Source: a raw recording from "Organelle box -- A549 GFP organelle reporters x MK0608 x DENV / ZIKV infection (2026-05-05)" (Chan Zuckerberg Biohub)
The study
Live human A549 lung adenocarcinoma cells carrying one GFP organelle marker and one mCherry virus reporter were imaged in 3D, with or without dengue (DENV) or Zika virus, and with MK-0608 (an inhibitor of viral genome replication) or its solvent DMSO.

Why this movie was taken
It is one of 16 fields of the uninfected, DMSO (vehicle) well, a control for the infected and drug-treated wells. Top left: GFP-SEC61B, an endoplasmic reticulum marker (maximum projection, perhaps not the cells' whole depth). Top right: label-free phase, one plane. Bottom left: mCherry pAL40, a DENV infection sensor; from general knowledge, such sensors are anchored in the endoplasmic reticulum and move into the nucleus once a viral protease cuts them. Bottom right: merge, GFP green, mCherry magenta. Spinning-disk confocal, 0.353 µm per pixel. Only 4 frames, at 0, 6, 12 and 18 h after the first, so cells can move, divide or detach unseen. Fluorescence is shown at gamma 0.7 with fixed contrast; the brightest parts can saturate. No correction for bleaching, drift or focus. Fields of one well may overlap.

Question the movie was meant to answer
Without virus or drug, how do the reticulum marker, the sensor's location and brightness, and the cells' shape and number compare across 18 h?

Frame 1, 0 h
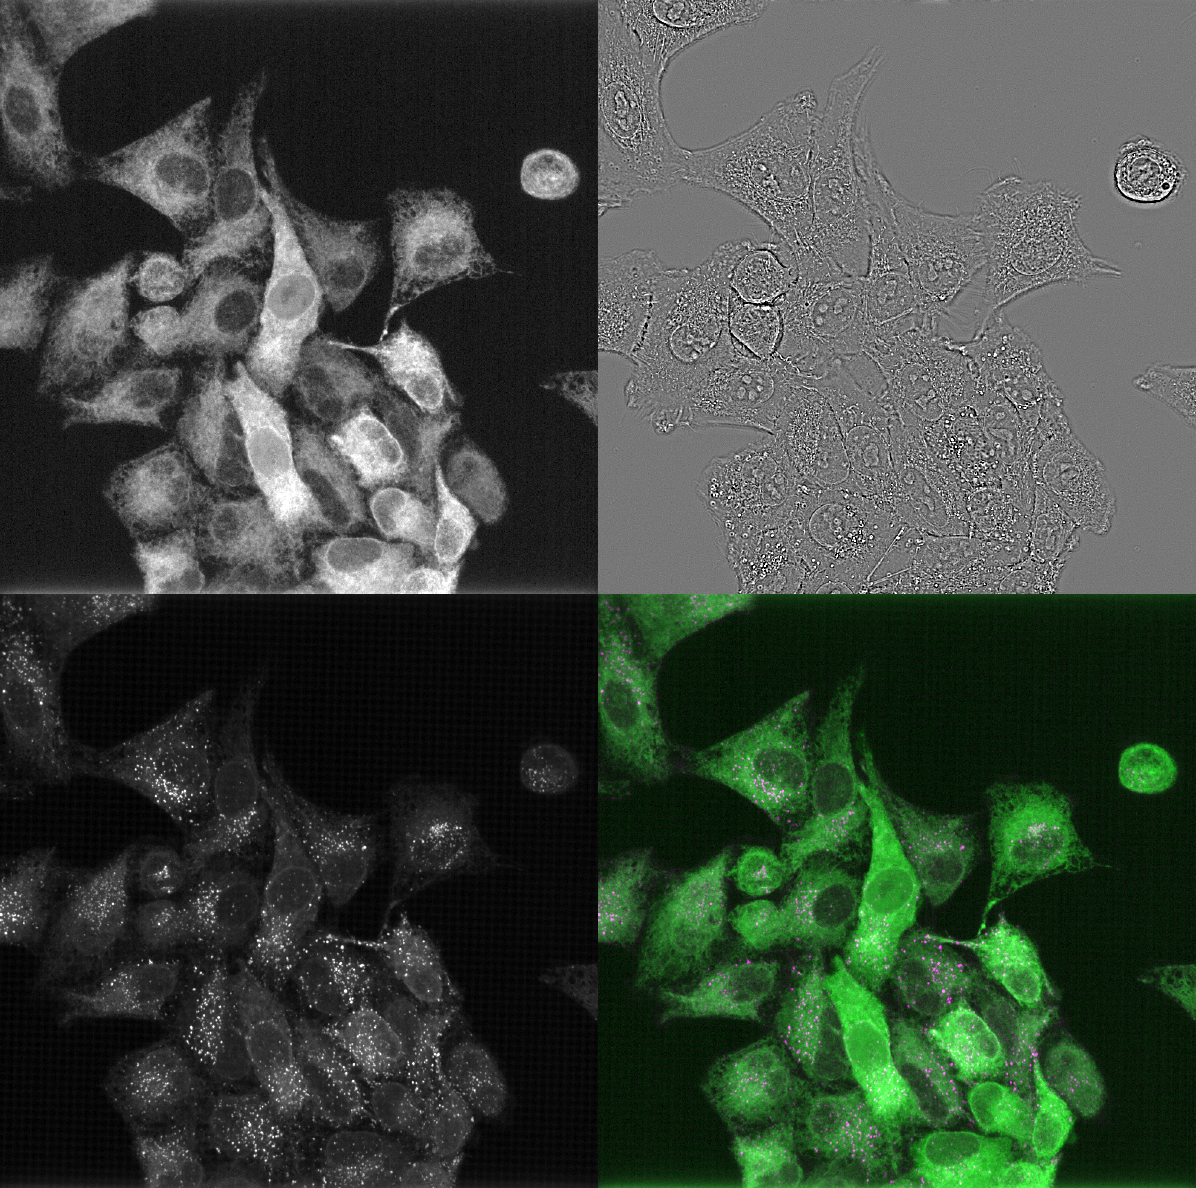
These A549 cells, epithelial-like lung carcinoma cells that spread, crawl and divide, are growing as a loose island with free space around it. GFP-SEC61B sits in the reticulum membrane, marking the nuclear envelope and the sheets and tubules continuous with it. Flaviviruses remodel this membrane to replicate, and their protease should cut the pAL40 sensor, sending mCherry into the nucleus. With neither virus nor MK-0608, this well tests how far both reporters and the cells drift on their own.

At the start, the reticulum looks intact: a dense perinuclear network thins to a lacy mesh at spread edges, and many nuclei are rimmed. Marker level varies several-fold between neighbours, probably from unequal expression; haze over nuclei in the brightest cells is likely reticulum above and below them in the projection.

The sensor is mostly outside nuclei, as expected if uncut, with a faint cytoplasmic pool and many bright puncta, often clustered near the nucleus. The puncta could be lysosomes, where mCherry keeps its fluorescence (PMC3931630), or sensor aggregates; no lysosomal marker distinguishes them.

Most cells are flat and attached. Two adjoining round cells may be recent daughters. A lone round cell, about 20 µm across, has what looks like a smooth nuclear outline in phase, a small vacuole and surface blebs, so weak or lost adhesion fits it better than mitosis.

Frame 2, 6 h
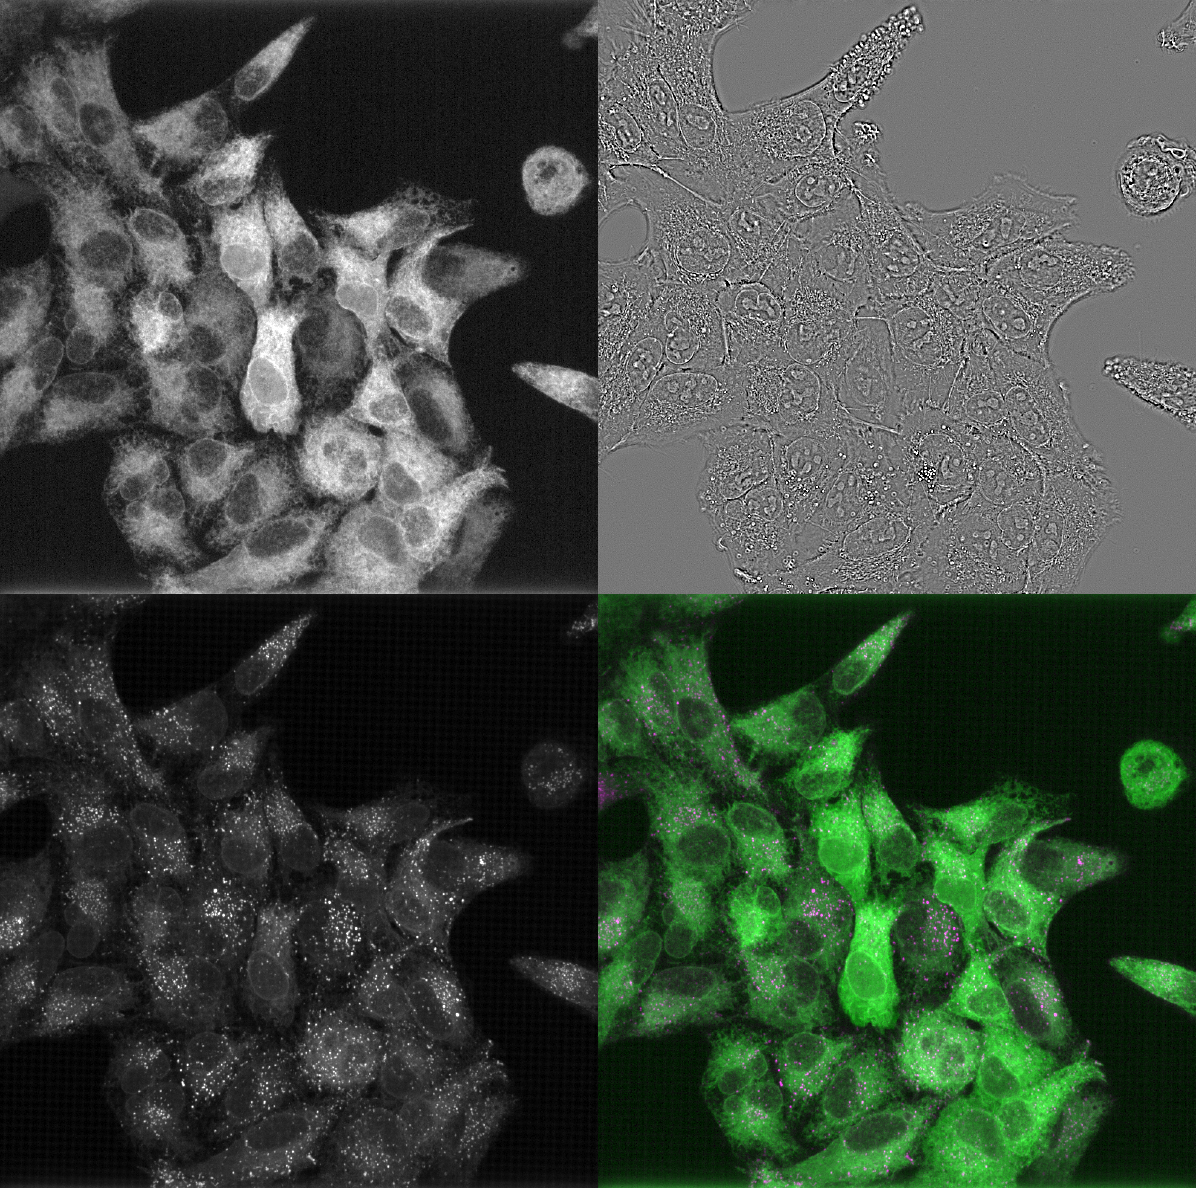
The island is closing its gaps: A549 cells have crawled, changed shape and packed more tightly, raising the covered area from about 59% to 69% of the field. The largest gain is at the upper left, where most of the space open at 0 h is now covered. More nuclei are in view, which fits division, migration into the field or both; six-hour spacing hides which. The two adjoining round cells are no longer recognisable as a round pair, consistent with daughters respreading, though they cannot be traced.

The lone round cell remains in almost the same place but has widened from about 20 to 24 µm, still with an apparent nuclear outline in phase. It is therefore probably a poorly attached interphase cell starting to flatten. Low in the island, one cell with a round outline has a patchy, lobed gap in its reticulum; phase shows a flat cell with an intact nuclear outline and nucleoli, so reticulum probably lies over or folds into an interphase nucleus.

Elsewhere GFP-SEC61B still marks continuous networks and nuclear rims, with the same uneven expression. The pAL40 sensor still gives extranuclear puncta and faint cytoplasm, with some faint nuclear rims, supporting reticulum anchoring. No nuclei have filled with mCherry, so migration and crowding alone have not mimicked cleavage.

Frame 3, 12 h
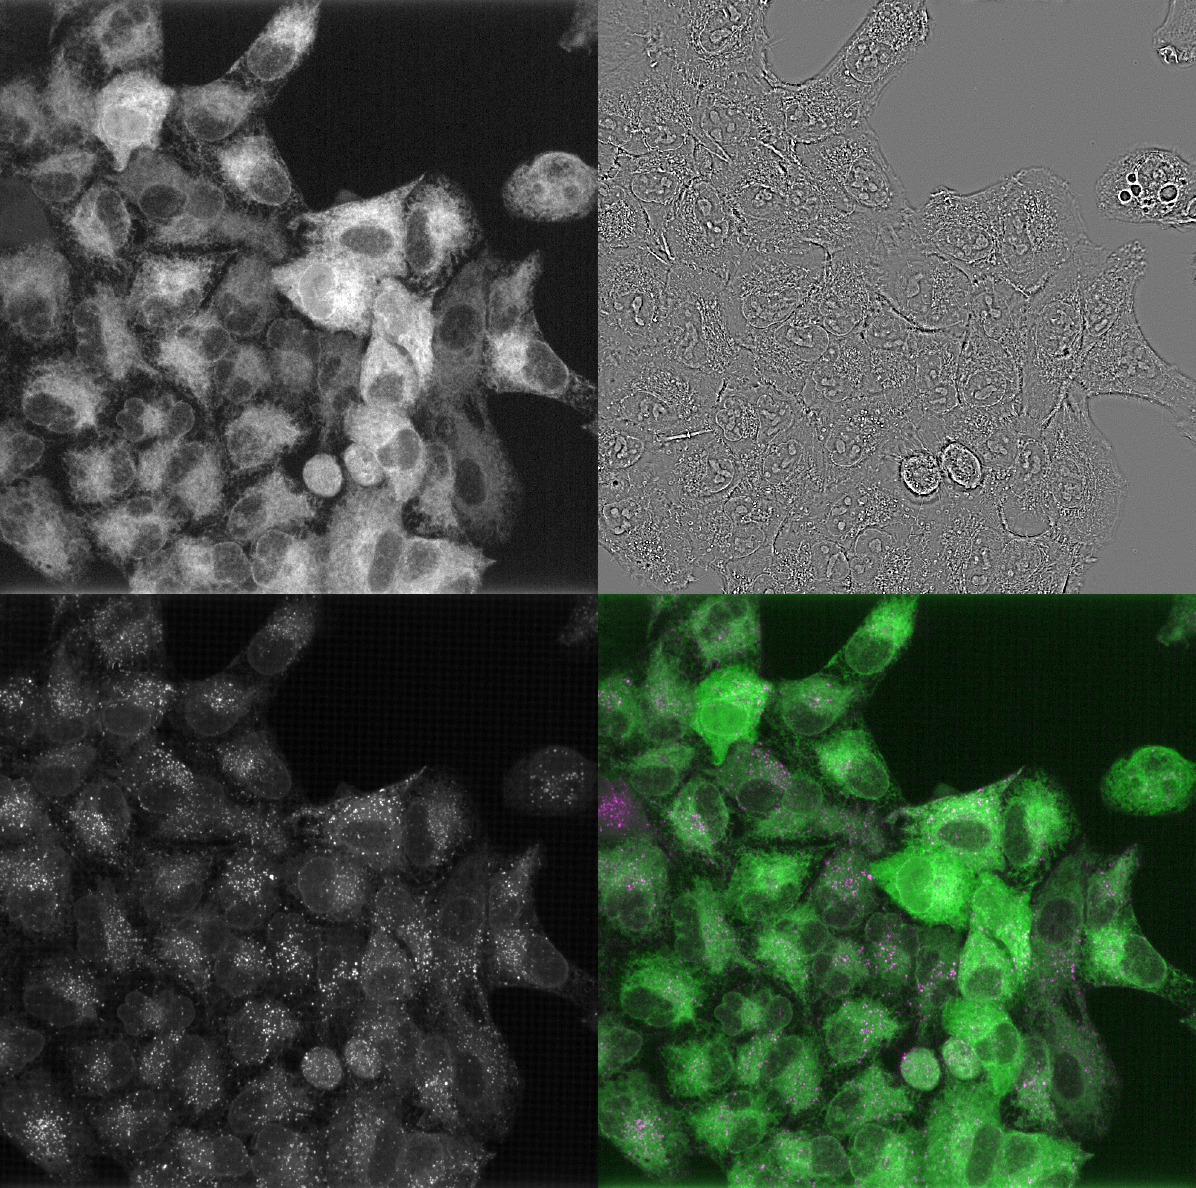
The A549 sheet is still filling in: cells now cover the lower-left space that was open at 6 h, and nuclei are more numerous and closer together. Division probably contributes alongside migration, since two small round cells now sit side by side low in the island, bright-edged in phase, as expected of daughters at the end of mitosis; shrinking, dying cells are the alternative. Their mother cannot be identified across the gap.

The lone cell has kept flattening, to a broad oval about 28 µm across, so it is not permanently arrested in a round shape. It still has an apparent nucleus in phase, yet it now contains several vacuoles, the larger of which exclude GFP-SEC61B, suggesting stress. Another cell has a lobed nucleus or several nuclei around central reticulum, a nuclear irregularity arising without virus.

Most cells keep reticular mesh, nuclear rims and extranuclear pAL40 puncta. GFP-SEC61B brightness is little changed, but the sensor puncta are dimmer, their typical peak about a fifth below 6 h, while the faint sensor signal between them has not fallen. The puncta therefore change even in uninfected cells. The round pair has diffuse mCherry throughout, probably from rounding and thickness rather than cleavage; no interphase nucleus has clearly filled.

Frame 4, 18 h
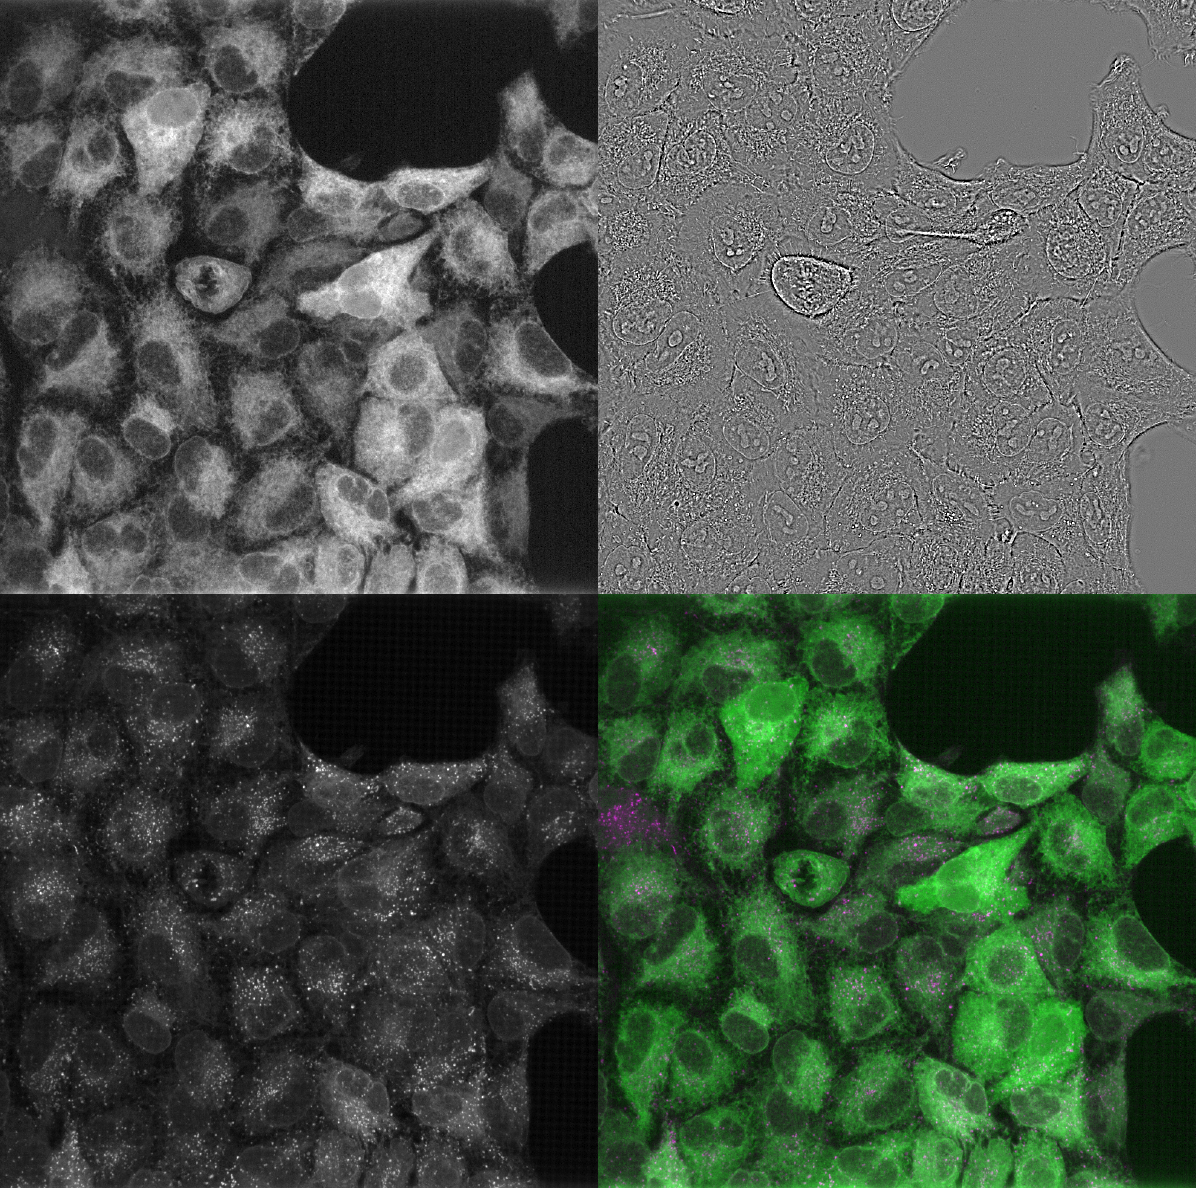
The A549 cells are still migrating and dividing: the right half, nearly two-fifths open at 12 h, is now about three-quarters covered and mostly bridged by cells, leaving smooth-edged bays. Near the centre, a rounded, phase-bright cell excludes GFP-SEC61B and pAL40 from an irregular middle with no smooth nuclear rim, and phase shows a column of dense texture there. This fits mitosis after envelope breakdown, with reticulum pushed outside the spindle and chromosomes gathering into a plate, though no DNA marker confirms it.

The 12 h round pair is gone, perhaps respread or detached, and the vacuolated cell is no longer recognisable; its fate is unknown. Low in the sheet, some cells appear to hold lobed or multiple nuclei.

Most cells keep reticular mesh, nuclear rims and extranuclear pAL40 puncta, with no strong nuclear filling. The puncta are as dense per cell area as at the start, but their typical peak is about 30% lower. Over 18 h, uninfected vehicle-treated cells therefore change mainly in shape, position and density; both reporters keep their basic distributions, while the sensor puncta fade.

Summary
The A549 cells form a growing, crawling epithelial-like sheet. GFP-SEC61B marks their reticulum, which is continuous with the nuclear envelope. The uncut pAL40 sensor should share that membrane and report infection only when a viral protease releases mCherry to the nucleus.

At 0 h the cells are a loose island covering about 59% of the field. By 6 h they have packed together and covered much of the upper left (69%); by 12 h they fill the lower left (79%), and by 18 h they bridge most of the right (88%), leaving smooth-edged bays. Nuclei in view rise from roughly 30 to more than 50. Division probably contributes alongside migration: round pairs at 0 and 12 h and a mitotic-looking cell at 18 h support it, but six-hour gaps hide each event.

Throughout, spread cells keep a perinuclear reticulum thinning to mesh, while the sensor stays in extranuclear puncta, faint cytoplasm and faint nuclear rims. One isolated cell, round at 0 h with an apparent nuclear outline, flattens from about 20 to 28 µm by 12 h while becoming vacuolated, then cannot be identified.

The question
The movie answers this partly. Reticulum organisation and typical GFP-SEC61B brightness are stable across all four frames, with uneven expression between cells throughout. The sensor remains mainly extranuclear. Some nuclei carry faint mCherry near the cytoplasmic level, and the round pair at 12 h is diffusely labelled, but no spread cell shows convincing nuclear filling. A related reticulum-anchored reporter entered nuclei from about 8 h after dengue infection (PMC9640912), so 18 h without filling is a useful baseline. Sensor puncta do change: their typical peak falls about 30% by 18 h, while their width and their number per cell area hold steady and the diffuse signal does not fall. The same fading, by roughly 20 to 30%, appears in three other fields of this well and in one uninfected field with MK-0608, so it needs neither virus nor this vehicle-only condition. Uniform bleaching alone does not fit, and the unchanged width gives no support to focus loss; dilution by growth or turnover of the puncta could explain it. Cell density rises clearly, and isolated, pointed cells give way to a packed sheet. Exact counts and division rates need segmentation and closer frames; comparison with virus needs the infected wells, and a drug comparison needs all fields.

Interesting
1. At 12 and 18 h, a cell at the left edge has clear pAL40 puncta but only about a quarter of its neighbour's GFP-SEC61B signal; similar cells occur in other fields. Puncta therefore probably do not need high marker expression, and are not simply GFP bleed-through. I am fairly confident of the mismatch, less of its cause. Sorting cells by marker level and staining for LAMP1 would test whether the puncta are lysosomal.

2. Several cells at 12 and 18 h appear to have lobed or multiple nuclei, and another field of this well has large cells with several nuclei in all four frames, so these arise without virus or drug. Failed cytokinesis or faulty chromosome segregation could produce them, but overlapping cells in the projection could look alike. I am moderately sure of the shapes. A DNA dye, single z-planes and imaging every few minutes would distinguish these.

3. The rounded cell at 18 h keeps discrete sensor puncta outside its cleared centre. If it is mitotic, as is likely, puncta persist at least into mitosis and could be inherited unequally, contributing to neighbours' differences. Inheritance itself was not seen. Tracking puncta with a chromosome marker into both daughters would test it.

